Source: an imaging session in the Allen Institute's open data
# A visual cortex that fires as much between the pictures as during them

A mouse that has seen the same eight photographs in 66 earlier sessions is shown them again, each in quarter-second flashes separated by gray. One might expect its primary visual cortex to answer each flash and rest in the gaps. The 360 excitatory neurons recorded here were just as active in the gaps. On average their activity peaked just before a repeated picture appeared, and its arrival briefly cut that activity by more than a third. Of the cells that kept time with the flashes, three in five peaked after the picture had gone.

The mouse also added an experiment of its own. Halfway through the hour it stopped working for water and began to sprint. The cortex became quieter, yet it went on signalling which picture was present and when it changed.

## The circuit and the experiment

The cells lay 175 µm deep, in layer 2/3 of the primary visual cortex of a seven-month-old male. Excitatory neurons in this layer receive visual input largely through layer 4, excite one another, and project to higher visual areas. Local inhibitory neurons keep their firing sparse, and signals about movement and arousal adjust their responsiveness.

The neurons made the slow calcium indicator GCaMP6s and were imaged 31 times a second. Activity here means calcium transients: abrupt rises in a cell's fluorescence beyond the glow of the surrounding axons and dendrites. Transients probably mark bursts and miss many single spikes. They were rare. The median cell produced 16 in the hour-long task, and 40 cells produced half of the total. A typical transient raised fluorescence by 19%, and one in a hundred by more than 120%.

A picture appeared for 250 ms, followed by 500 ms of gray. It repeated until it changed to another, and a lick just after the change earned water. Early licks postponed the change. The hour held 229 changes and 137 occasions on which a repeat was left out. Five minutes of gray screen came before and after, followed by ten showings of a 30-second film.

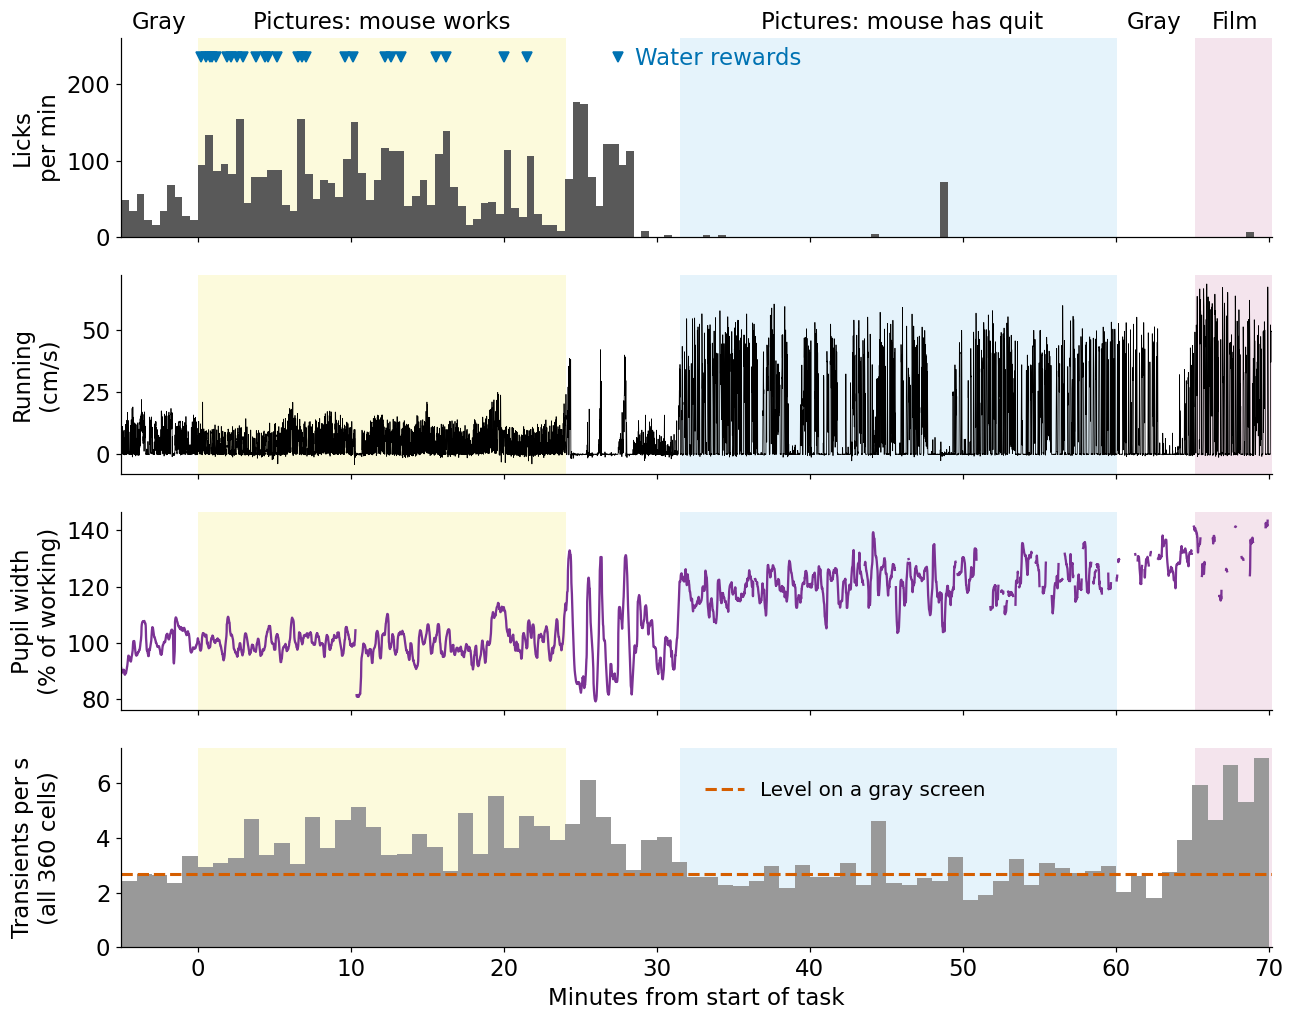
The figure shows the two phases of behaviour. For the first 24 minutes the mouse worked, impulsively. It lunged on its running disc and licked about every three seconds. It caught 20 of 37 changes (54%), but after a pause in licking it also answered 28% of repeats. Following an unsettled interval it quit, and from about minute 32 it missed all 164 changes. It was far from drowsy: its pupil, when it could be tracked, was 21% wider, and it spent 44% of the time running, at an average of 33 cm/s.

All measurements below come from this one field of cells in one mouse. Ranges in parentheses are 95% confidence intervals.

## 1. Different cells take turns across the picture and the gap

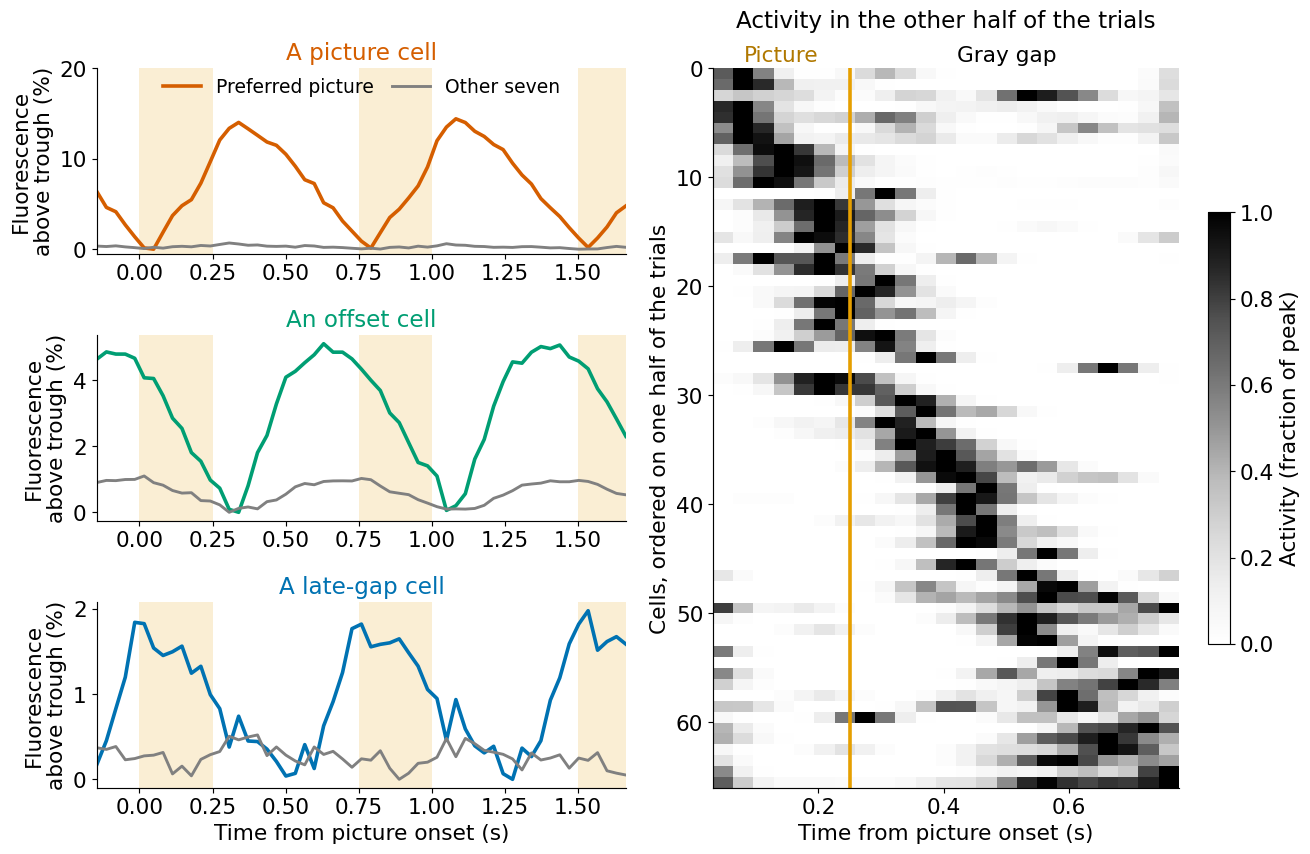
By a conservative count, 87 cells (24%) fired at a consistent moment in the cycle for at least one picture. With timing scrambled, fewer than one cell did so on average. Their preferred moments covered the whole cycle, and it helps to divide the sequence into three parts. Thirty-three picture cells peaked within 330 ms of picture onset, a limit that allows for the visual delay. Twenty-two offset cells peaked between 330 and 500 ms. Thirty-two late-gap cells peaked later still, when the screen had been blank for at least a quarter of a second.

The left panels show one cell of each kind. The offset and late-gap cells begin to brighten during the gray, so their signal cannot be the slow decay of the indicator. The right panel shows the cells whose timing was clear from half of the trials. Their order holds on the other half: 85% of peak times recurred to within 100 ms.

The picture cells cared most which picture was shown. On independent trials, the median picture cell fired 7 times more for its preferred picture than for the others. The factor was roughly four for offset cells, an uncertain value from so few, and about two for late-gap cells. Single cells were unreliable. The median timed cell gave a transient on 3% of showings of its preferred picture, and only four cells exceeded 25%. An average cycle engaged just 2.5 of the 360 cells.

Even so, transients during one flash identified the picture 42% of the time, against a chance level of 12.5%. Transients that began in the gap identified it 30% of the time. The pattern that worked during the flash scored only 16% in the gap. The picture's identity thus outlasts the picture, but largely in different cells.

Offset cells probably respond to the picture's removal, which reverses every local contrast that its arrival created. The later firing has a precedent. Funayama and colleagues (2015, PLoS Biology) found that a flashed grating evokes a second, orientation-selective depolarization in mouse layer 2/3, starting about 400 ms later. The late-gap cells may show the same process with natural scenes.

## 2. Each picture silences the late-gap cells

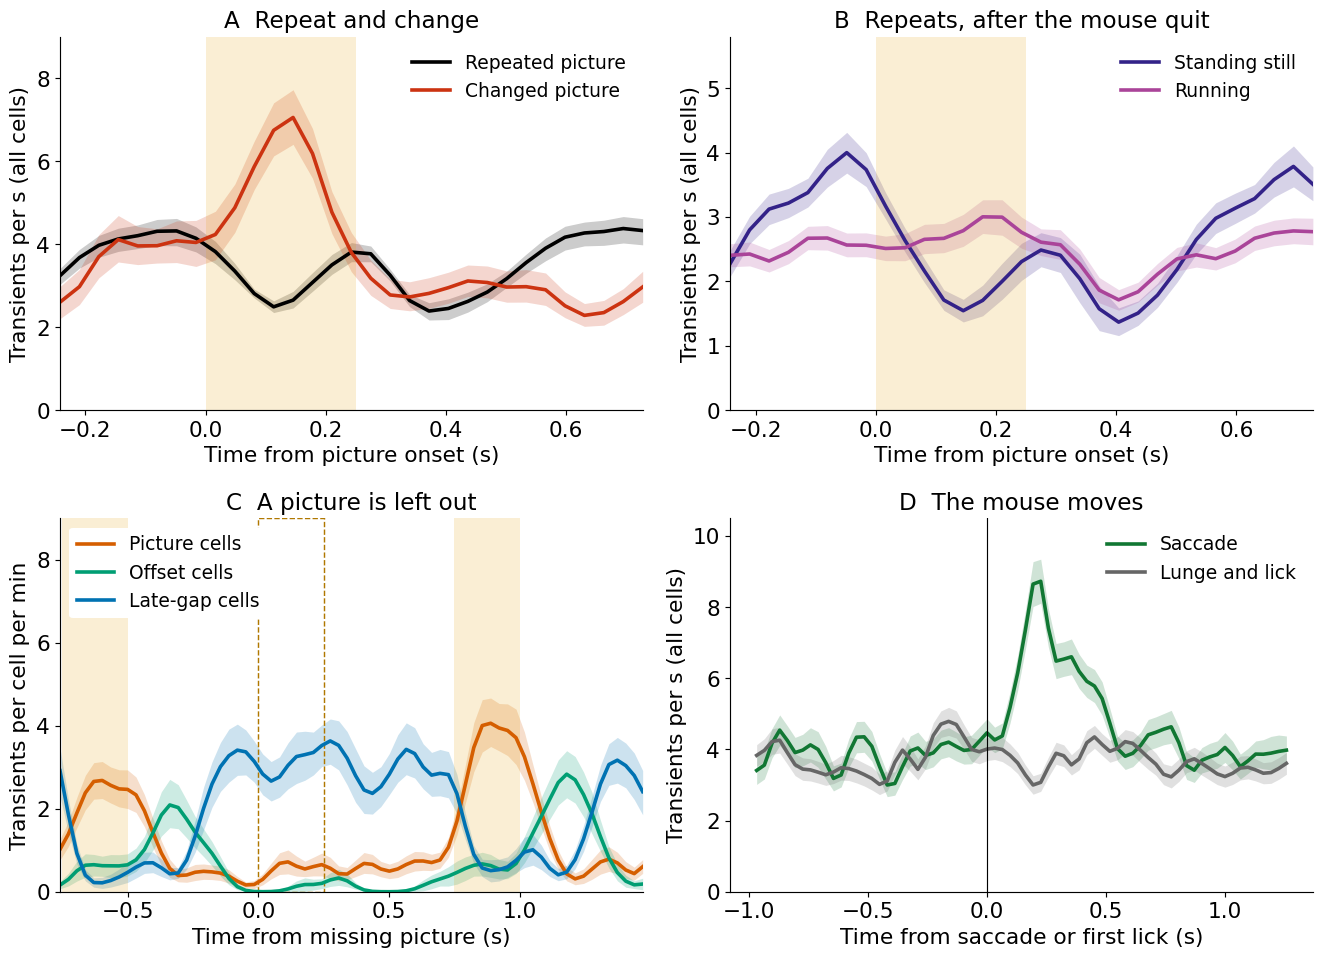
Panel A shows the whole population around a repeated picture (colored strips mark pictures, and bands show about one standard error). In the last 160 ms of the gap the cells together produced 4.3 transients per second. Between 65 and 195 ms after the picture appeared they produced 2.6, a fall of 38% (23–51%). The dip was deeper without the ten most active cells, so a few loud neurons do not explain it.

The dip was brief, and went no lower than the rate on a blank screen. Activity recovered to 3.8 per second as the picture ended, then dipped again early in the gap. Over all showings, the whole flash and the whole gap were nearly equal, at 3.1 and 3.2 per second. The dip also depended on the picture: two of the eight cut activity by about 70%, and three did not cut it at all.

The late-gap cells account for much of the dip, and all eight pictures suppressed them. Each gave about 4.4 transients per minute at the end of the gap and 0.7 during a picture, a suppression of 85%. They were also the cells most inclined to fire with nothing to see. They made up 9% of the population but supplied 41% of the transients during the long gray periods. Still, the gaps did more than restore their resting activity, which was only about 1.7 per minute.

Omitted pictures show what ends their firing (panel C). When the expected picture failed to come, the late-gap cells simply carried on, at 93% (69–116%) of their end-of-gap rate, until the next real picture stopped them. They gave no distinct burst at the moment the picture was due, and the offset cells stayed almost silent. The identity of the last picture could no longer be read out during the omission, scoring 13–15%. Whatever trace the gap holds appears to fade within about a second, although 137 omissions could hide a weak remnant.

A plausible mechanism is inhibition recruited by each picture, followed by a rebound. Inhibition was not measured, however, and across the eight pictures, less early activity did not predict more late activity.

Other work offers a second ingredient. With familiar pictures in this task, VIP interneurons, which can release excitatory cells from inhibition, ramp up during the gap and are suppressed by each picture (Garrett and colleagues, 2020, eLife). That study found such ramps rare in excitatory cells. Here, late-gap cells were over a third of all timed cells, and it is a reasonable guess that they ride on the VIP rhythm. Electrical recordings likewise show cortical firing continuing through omissions without a distinct response (Nitzan and Buzsáki, 2025, Science Advances). Nothing in this session requires the cells to predict the next picture.

## 3. A change turns the dip into a peak, for one flash only

When the picture changed, the same early window held 6.9 transients per second instead of 2.6, a factor of 2.6 (2.2–3.2; panel A). About half of the extra activity came from picture cells that preferred the new picture. Over a third came from cells with no detectable timing otherwise. The advantage was concentrated at the start of the response. It was 1.6-fold over the entire flash, and only 14% over flash and gap together.

One showing was enough to erase it. On the second flash of the new picture, early activity was 1.03 times that for later repeats. A pause restored some of it: after an omission had stretched the gap to 1.25 seconds, the same old picture drew 1.6 times (1.0–2.4) the usual early activity.

Changed and repeated pictures silenced the late-gap cells alike, to 0.6 and 0.7 transients per minute, although rates this low could conceal a difference. What followed did differ. While the mouse worked, population activity at the end of the gap was 63% (43–81%) lower after a change than after a repeat. Once it had quit there was no clear difference, so the missing late peak may reflect responding and reward.

These results fit a circuit in which picture-specific excitation weakens after one use and recovers over seconds, while suppression arrives with every flash. On average, suppression wins early in a repeat, and fresh excitation wins on changes. Depressing input synapses can support this task in network models (Hu and colleagues, 2021, PLoS Computational Biology). The synapses themselves were not observed here.

## 4. After the mouse quit, activity fell by a third and the signals survived

Between the working phase and the last half hour, population activity fell from 3.9 to 2.65 transients per second, a loss of 32% (25–39%). The bottom row of the first figure shows the step. The new rate matched that on a blank screen, so the stream of pictures now added nothing to the count. It changed which cells fired, and when.

A fading preparation is an unlikely cause. Gray-screen activity was 2.71 per second before the task and 2.65 after it, and the film at the very end drove the cells hardest. Movement explains at least part of the loss. Compared with moments of work free of licks and rapid eye movements, the drop was 22%, and less if smaller events are counted.

The information the task requires survived. A change raised early activity 2.7-fold while the mouse worked and 2.8-fold after it quit. One flash identified the picture 42% of the time before and 41% after. This cortex therefore kept reporting changes through a half hour in which the mouse ignored all of them, which suggests that the failure to respond arose downstream. During work, caught and missed changes did not differ detectably, but there were too few for a useful test.

The cause of the fall is open, because the mouse quit only once, and its licking, running, pupil and gaze all changed. Activity did not simply follow performance. It stayed at about 4 per second through the unsettled interval, when the mouse still licked but caught only one of 22 changes. A task-related input may have been withdrawn when the mouse stopped trying, or very high arousal may itself have quietened the cells. Activity with the widest third of pupils was 0.87 times (0.74–1.02) that with the narrowest third during work, and 0.64 times (0.52–0.81) during the unsettled interval.

## 5. Running flattens the dip

After quitting, the mouse alternated between sprinting and standing, which allows the two to be compared without licking or reward (panel B). In the standing mouse, a repeated picture cut population activity from 3.7 to 1.7 transients per second. In the running mouse the dip vanished, with 2.6 before the picture and 2.9 during it.

Running raised activity during the flash 1.6-fold (1.3–2.0), but raised the total over the cycle by only 15%. The picture could be identified on 46% of flashes during running and 37% during standing. Nearly half of the flattening came from a lower peak before the picture, owed in good part to one very active cell. Pictures still suppressed the late-gap cells by about 90% during running.

Running thus seems to strengthen visual excitation while leaving the suppression in place, although eye movements, poorly tracked by then, may contribute. Locomotion is known to increase the visual responses of these neurons, and to increase the activity of the main inhibitory classes as well (Pakan and colleagues, 2016, eLife). In this field, whether a familiar picture had a net suppressive effect at all depended on whether the mouse ran.

## 6. A flick of the eye drives the population when a repeated picture does not

In the first 36 minutes of recording, while the eye could be tracked well, the mouse made 296 clear saccades, or rapid eye movements. All but five went the same way, undoing a slow drift in the other direction. In the half second after a saccade, population activity rose from 3.7 to 6.6 transients per second, a factor of 1.8 (1.6–2.0), peaking at about 200 ms (panel D). That is comparable to the rate evoked by a picture change. Twenty-five cells were individually driven, where chance would give about four, and 14 of them had no timing to the pictures.

The response did not need a picture. About thirty saccades made on the gray screen before the task raised activity 2.1-fold (1.5–3.1). It did not need licking either, since saccades far from any lick doubled activity. Nor was it a result of tissue movement. Lunges and licks without a saccade shook the brain more, yet changed activity only by a factor of 1.1 (0.96–1.25).

Mouse visual cortex is known to receive a non-visual saccade signal from the pulvinar nucleus of the thalamus, which persists when the retinas are silenced (Miura and Scanziani, 2022, Nature). That input is a plausible source. A visual contribution remains possible, because a saccade also sweeps the edges of the screen across the retina.

## 7. The film wakes a largely different population

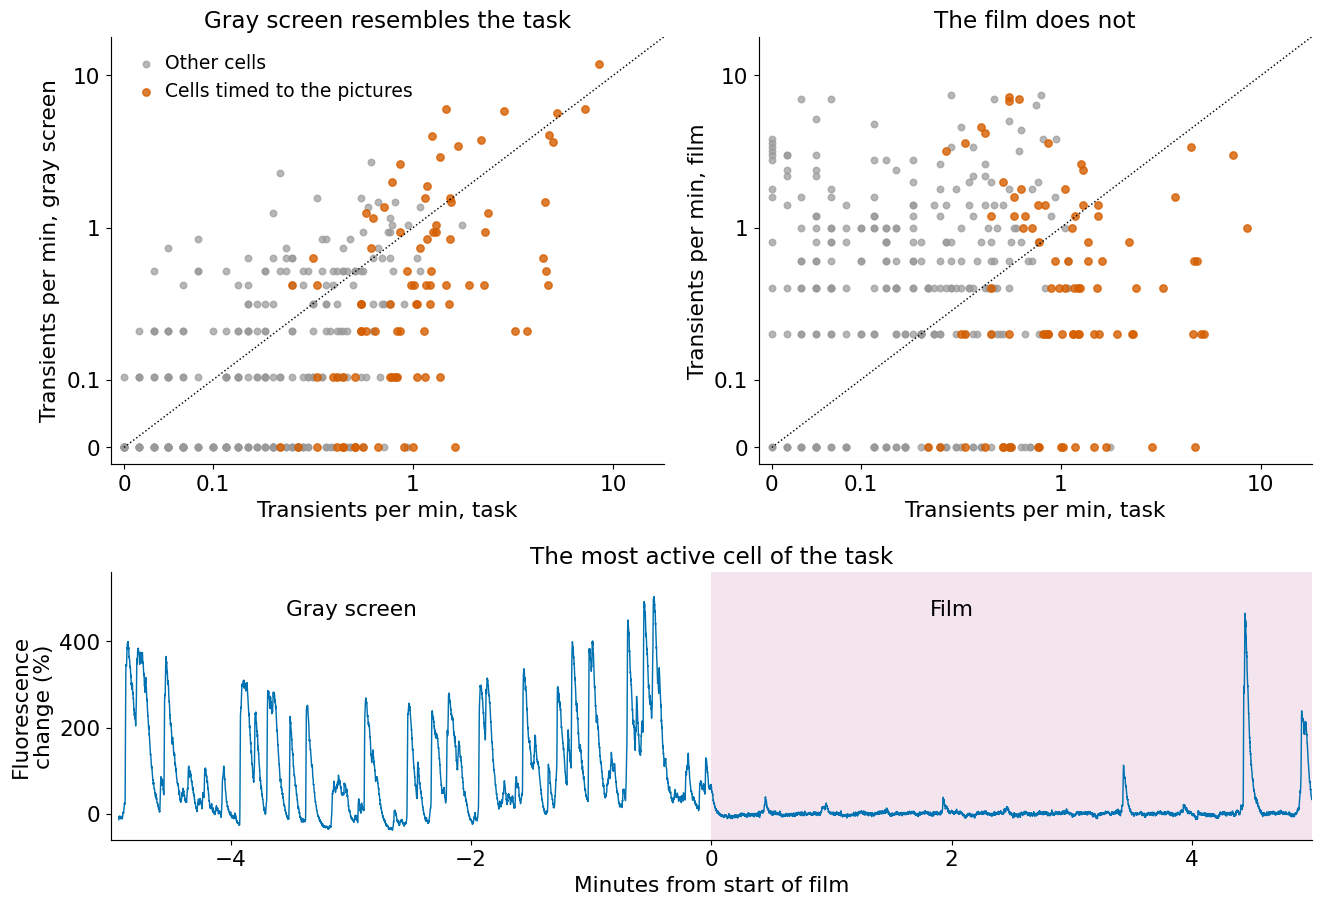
The many quiet cells were capable of much more. The film raised population activity to 5.9 transients per second, more than twice the rate late in the task. The increase was present even when the mouse stood still, at 4.1 against 2.4. Ninety-six cells fired at repeatable moments in the film. Only 19 of them were among the cells timed to the pictures, close to the 23 expected if the two groups were unrelated. The other 77 went from a median of 0.15 transients per minute in the task to 2.0 in the film.

A cell's activity during the task predicted its activity on a blank screen, with a rank correlation of 0.58. It did not predict its activity in the film, where the correlation was 0.00. The film's own ranking was stable, at 0.68 between its first and last five showings. Cells are found only if they fire at some point, which may push the task–film correlation down somewhat.

The most active cell of the task, a late-gap cell, shows the exchange in extreme form (bottom panel). On the gray screen it alone produced 20% of the summed transient amplitude of all 360 cells, and it spent half its time more than 50% above its baseline brightness. When the film began it nearly stopped, and its share fell to 1%. For this cell, continuous visual input seems to do for minutes what each flash does for a fraction of a second. The other late-gap cells were far less affected, keeping about two thirds of their gray-screen rate.

The film offers motion and many more features than eight still pictures, which may be enough to explain the new recruits. Long familiarity may also have weakened responses to the pictures, as Garrett and colleagues reported. Without unfamiliar still pictures, this session cannot separate the two.

## What the session suggests

In this patch of cortex, an hour of well-known pictures engaged many of the same cells as a blank screen and, once the mouse had quit, no more total activity. The pictures mainly organized that activity. A few selective cells answered each flash, others fired just after its end, and spontaneously active cells were silenced and then released. Against this low background, a changed picture, an eye movement and a moving scene each stood out. One simple reading is a balance between excitation that adapts quickly and suppression that persists through repeats. Recording the inhibitory neurons alongside these cells, and varying the length of the gap, would test it.

